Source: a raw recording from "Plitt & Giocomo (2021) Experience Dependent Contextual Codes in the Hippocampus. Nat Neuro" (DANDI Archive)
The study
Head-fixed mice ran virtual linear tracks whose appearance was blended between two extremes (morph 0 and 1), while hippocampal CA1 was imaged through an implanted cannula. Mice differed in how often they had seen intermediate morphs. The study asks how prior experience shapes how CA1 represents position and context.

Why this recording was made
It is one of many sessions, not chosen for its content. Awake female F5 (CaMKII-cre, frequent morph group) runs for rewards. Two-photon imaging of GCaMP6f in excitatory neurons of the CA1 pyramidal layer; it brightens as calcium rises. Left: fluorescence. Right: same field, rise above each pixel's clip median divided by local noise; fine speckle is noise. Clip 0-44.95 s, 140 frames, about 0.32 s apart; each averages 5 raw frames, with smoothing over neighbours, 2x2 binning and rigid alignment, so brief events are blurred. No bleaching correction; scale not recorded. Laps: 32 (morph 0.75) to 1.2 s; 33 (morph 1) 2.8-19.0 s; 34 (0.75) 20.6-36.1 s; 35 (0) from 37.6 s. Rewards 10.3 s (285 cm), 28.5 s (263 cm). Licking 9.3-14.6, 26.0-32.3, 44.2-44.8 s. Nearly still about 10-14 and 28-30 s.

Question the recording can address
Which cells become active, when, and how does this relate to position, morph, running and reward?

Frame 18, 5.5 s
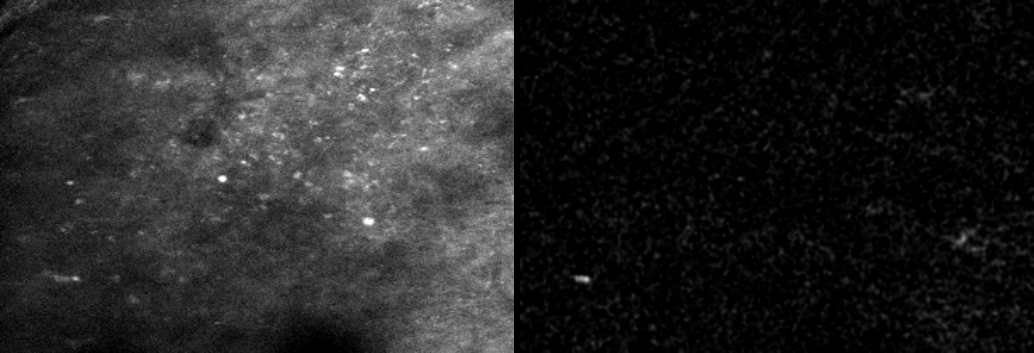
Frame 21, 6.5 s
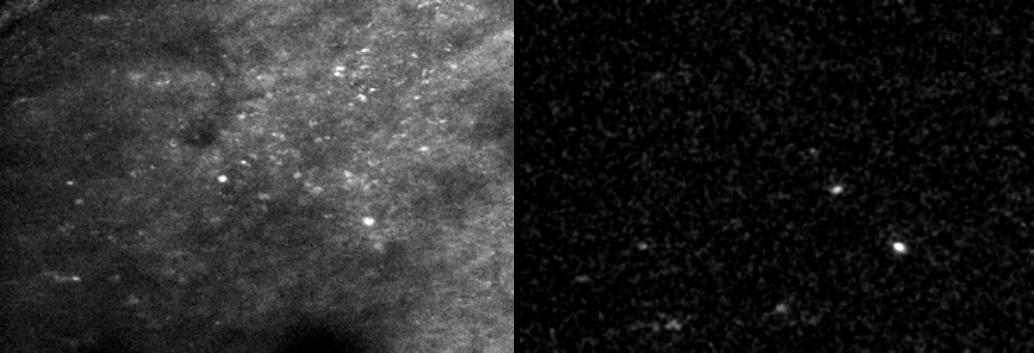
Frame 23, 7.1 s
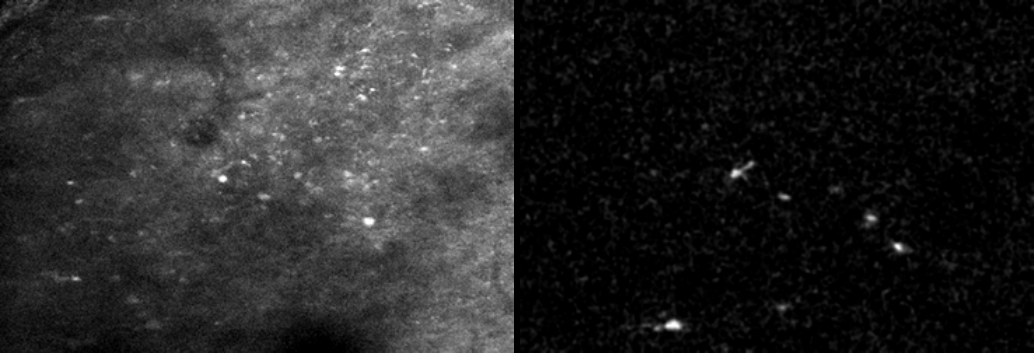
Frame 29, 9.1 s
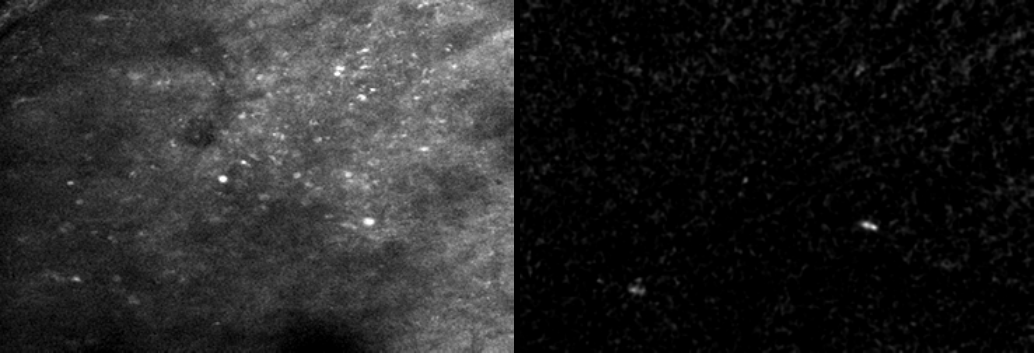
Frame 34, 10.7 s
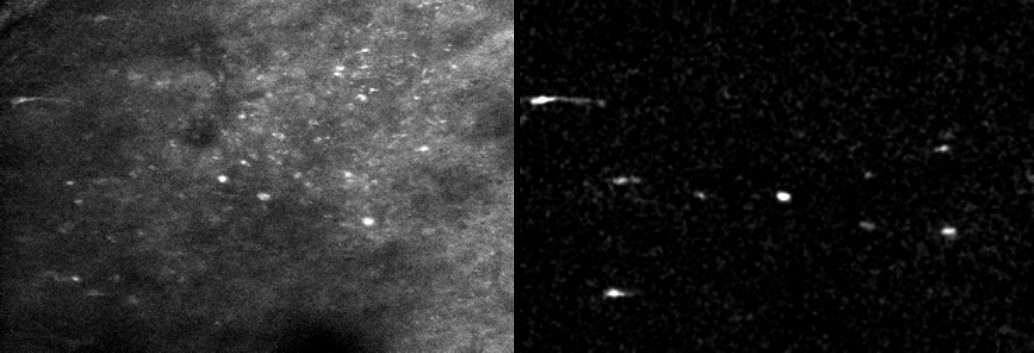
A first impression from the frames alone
One pyramidal cell fires early on the track in all three morphs, strengthening from morph 1 to 0.75 to 0. Seen: the same site is a bare trace at 4.9 s (lap 33, morph 1), moderate at 21.7-23.0 s (lap 34, 0.75) and strong from 39.8 to 41.1 s (lap 35, 0). In the notes F5 is near 100 cm at 22.3 s and again at about 40.1 s. The notes read the lap 35 firing as a shift from a late-lap field, but an early-track response was already present in lap 34. Known: rate remapping changes the strength of a field without moving it. Inference: this may be a stable early field graded by morph, alongside a separate late-lap response (end of lap 32 and about 16.5-17.8 s). It could equally be lap-to-lap gain, drift over time or slower running.

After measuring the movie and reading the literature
One cell's early-track response differs across three laps
One mouse brain cell lit up near the same early spot on three virtual-track laps, weakly, then moderately, then strongly, but with one lap per track version the recording cannot tell an effect of the track from lap-to-lap variation, time or slower running.

What is missing comes first. The test that would decide this, the same cell over the whole session against morph, speed and lap number, cannot be run: the clip holds one cell and one early-track pass per morph.

Within that limit the observation stands. The cell (x 329, y 215) shows the same footprint each time (correlations 0.87-0.98), and its early-track peaks are 0.23, 0.37 and 0.75 dF/F in laps 33, 34 and 35. Removing earlier calcium leaves 0.08, 0.23 and 0.71. Lap 33 is marginal: above quiet frames (z 2.65 and 5.6 against maxima 1.7 and 2.1), but poorly shaped once isolated (r 0.49). Activity centres at 96, 86 and 106 cm. Over a matched 50-135 cm, activity per frame still rises 2.7-fold; my earlier wider window had understated this.

Could processing have made it? Averaging and smoothing blur brief events, so peaks on fast laps may be lowered relative to lap 35; they cannot explain laps 33 against 34, run at equal speed. The activity panel nearly saturates, so fluorescence was used. Reference somata show no focus change. Excerpting is the real problem: it leaves one lap per morph, and morph falls as lap number rises.

The cause is untested. For ordinary variation: the cell's late response at the same morph and the same stretch differs 2.9-fold between laps 32 and 34 (0.69 and 0.24 of the lap 35 event), though that is one pair with a truncated lap. Elsewhere 11 of 37 same-morph early cell-pairs differ 2.7-fold or more. Speed fell from 59 to 33 cm/s in lap 35.

Several results go the other way. The lap 33 to 35 ratio is rarely matched at one morph (7.8-fold or more in 1 of 37; 5.5-fold or more in 4). Of ten late cells in this clip only this one changed 2.7-fold between laps 33 and 34. In F2, different-morph pairs vary more often (9 of 23, 8 of 20) than the same-morph pair (4 of 21), untested for significance. The rising order in 4 of 16 regions is what chance allows (P 0.27), and only this cell of the four was visibly active before lap 35.

I therefore lower variation with slower running to about 55%, against 25% for morph-graded rate remapping and 15% for growth over time. A full late-to-early shift is not supported, since early activity precedes lap 35.

The nearest paper opened, PMC10120768, describes in-field rate changes at a fixed place; single cells changing along a morph sequence are also in print. The source paper was not in the open collection. At most this is another, unproven example.

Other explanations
1. Morph-graded rate remapping of an early field (about 25%). For: similar place, order follows morph, points 1-5 above. Against: 1 lap per morph; morph is inseparable from lap order and, at morph 0, from speed; the late response changed 2.9-fold at constant morph. Four of 16 strong early-window ROIs show the rising order, as chance would allow (expected 1 in 6; P 0.27), and of those four only this cell was visibly active before lap 35.
2. Drift or growth of the field over laps 33-35 (about 15%). For: amplitude rises with lap number. Nothing here separates it from morph.
3. Neighbour or neuropil signal or focus/display artefact accounting for the order (about 5%). Mainly a doubt about lap 33 (isolated shape r 0.49). Laps 34 and 35 show the cell's own footprint, and reference somata are steady.
4. A full shift of a late field to an early one (the earlier note). Not supported as stated: early activity is present in lap 34 and probably lap 33. Late track in lap 35 is not in the clip.

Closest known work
Nearest opened: PMC10120768 (passages read), two-photon imaging of retrosplenial cortex and CA1 on virtual tracks. Same: fields hold position while in-field activity changes, called rate remapping. Differs: the passage concerns retrosplenial cells with shifted objects, no blended morph axis, population test. What is left as new: only this single example on a morph axis, unproven.
PMC4046921 (passages read): CA3 model citing recordings in which single cells change gradually or abruptly along a morph sequence. Differs: model, CA3, enclosures.
PMC9065029 (passages read): mouse CA1 in geometric morphs over 32 days, heterogeneous single-cell changes; cites Plitt & Giocomo. Differs: open arenas, one recorded environment per day.
PMC8137926 (passages read): CA1 fields less reliable across trials than CA3 on new virtual tracks. Differs: novelty, no morph.
PMC3137630 (passages read): multiple CA1 fields in large enclosures. Differs: rats, open field.

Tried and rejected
Deciding test, cannot be run: this ROI over the whole session against morph, speed and lap number (only 45 s supplied).
Registration to the same mouse's other sessions: unreliable.
First ratio survey: low floor let noise peaks inflate ratios; replaced.
A check per-frame means (2.2-fold) and the 27 cm/s speed: window too wide, biased against grading; replaced by the matched stretch.
Inter-lap signal at 19.4-20 s: mostly overlap with 318,225 and 328,223 (r 0.38), not counted.
Regression on speed: impossible with three laps.
Survey selection: it keeps only cells above a floor in both laps within 50 cm, so cells active in one lap only are left out and true variation is understated; small noise events can enter.

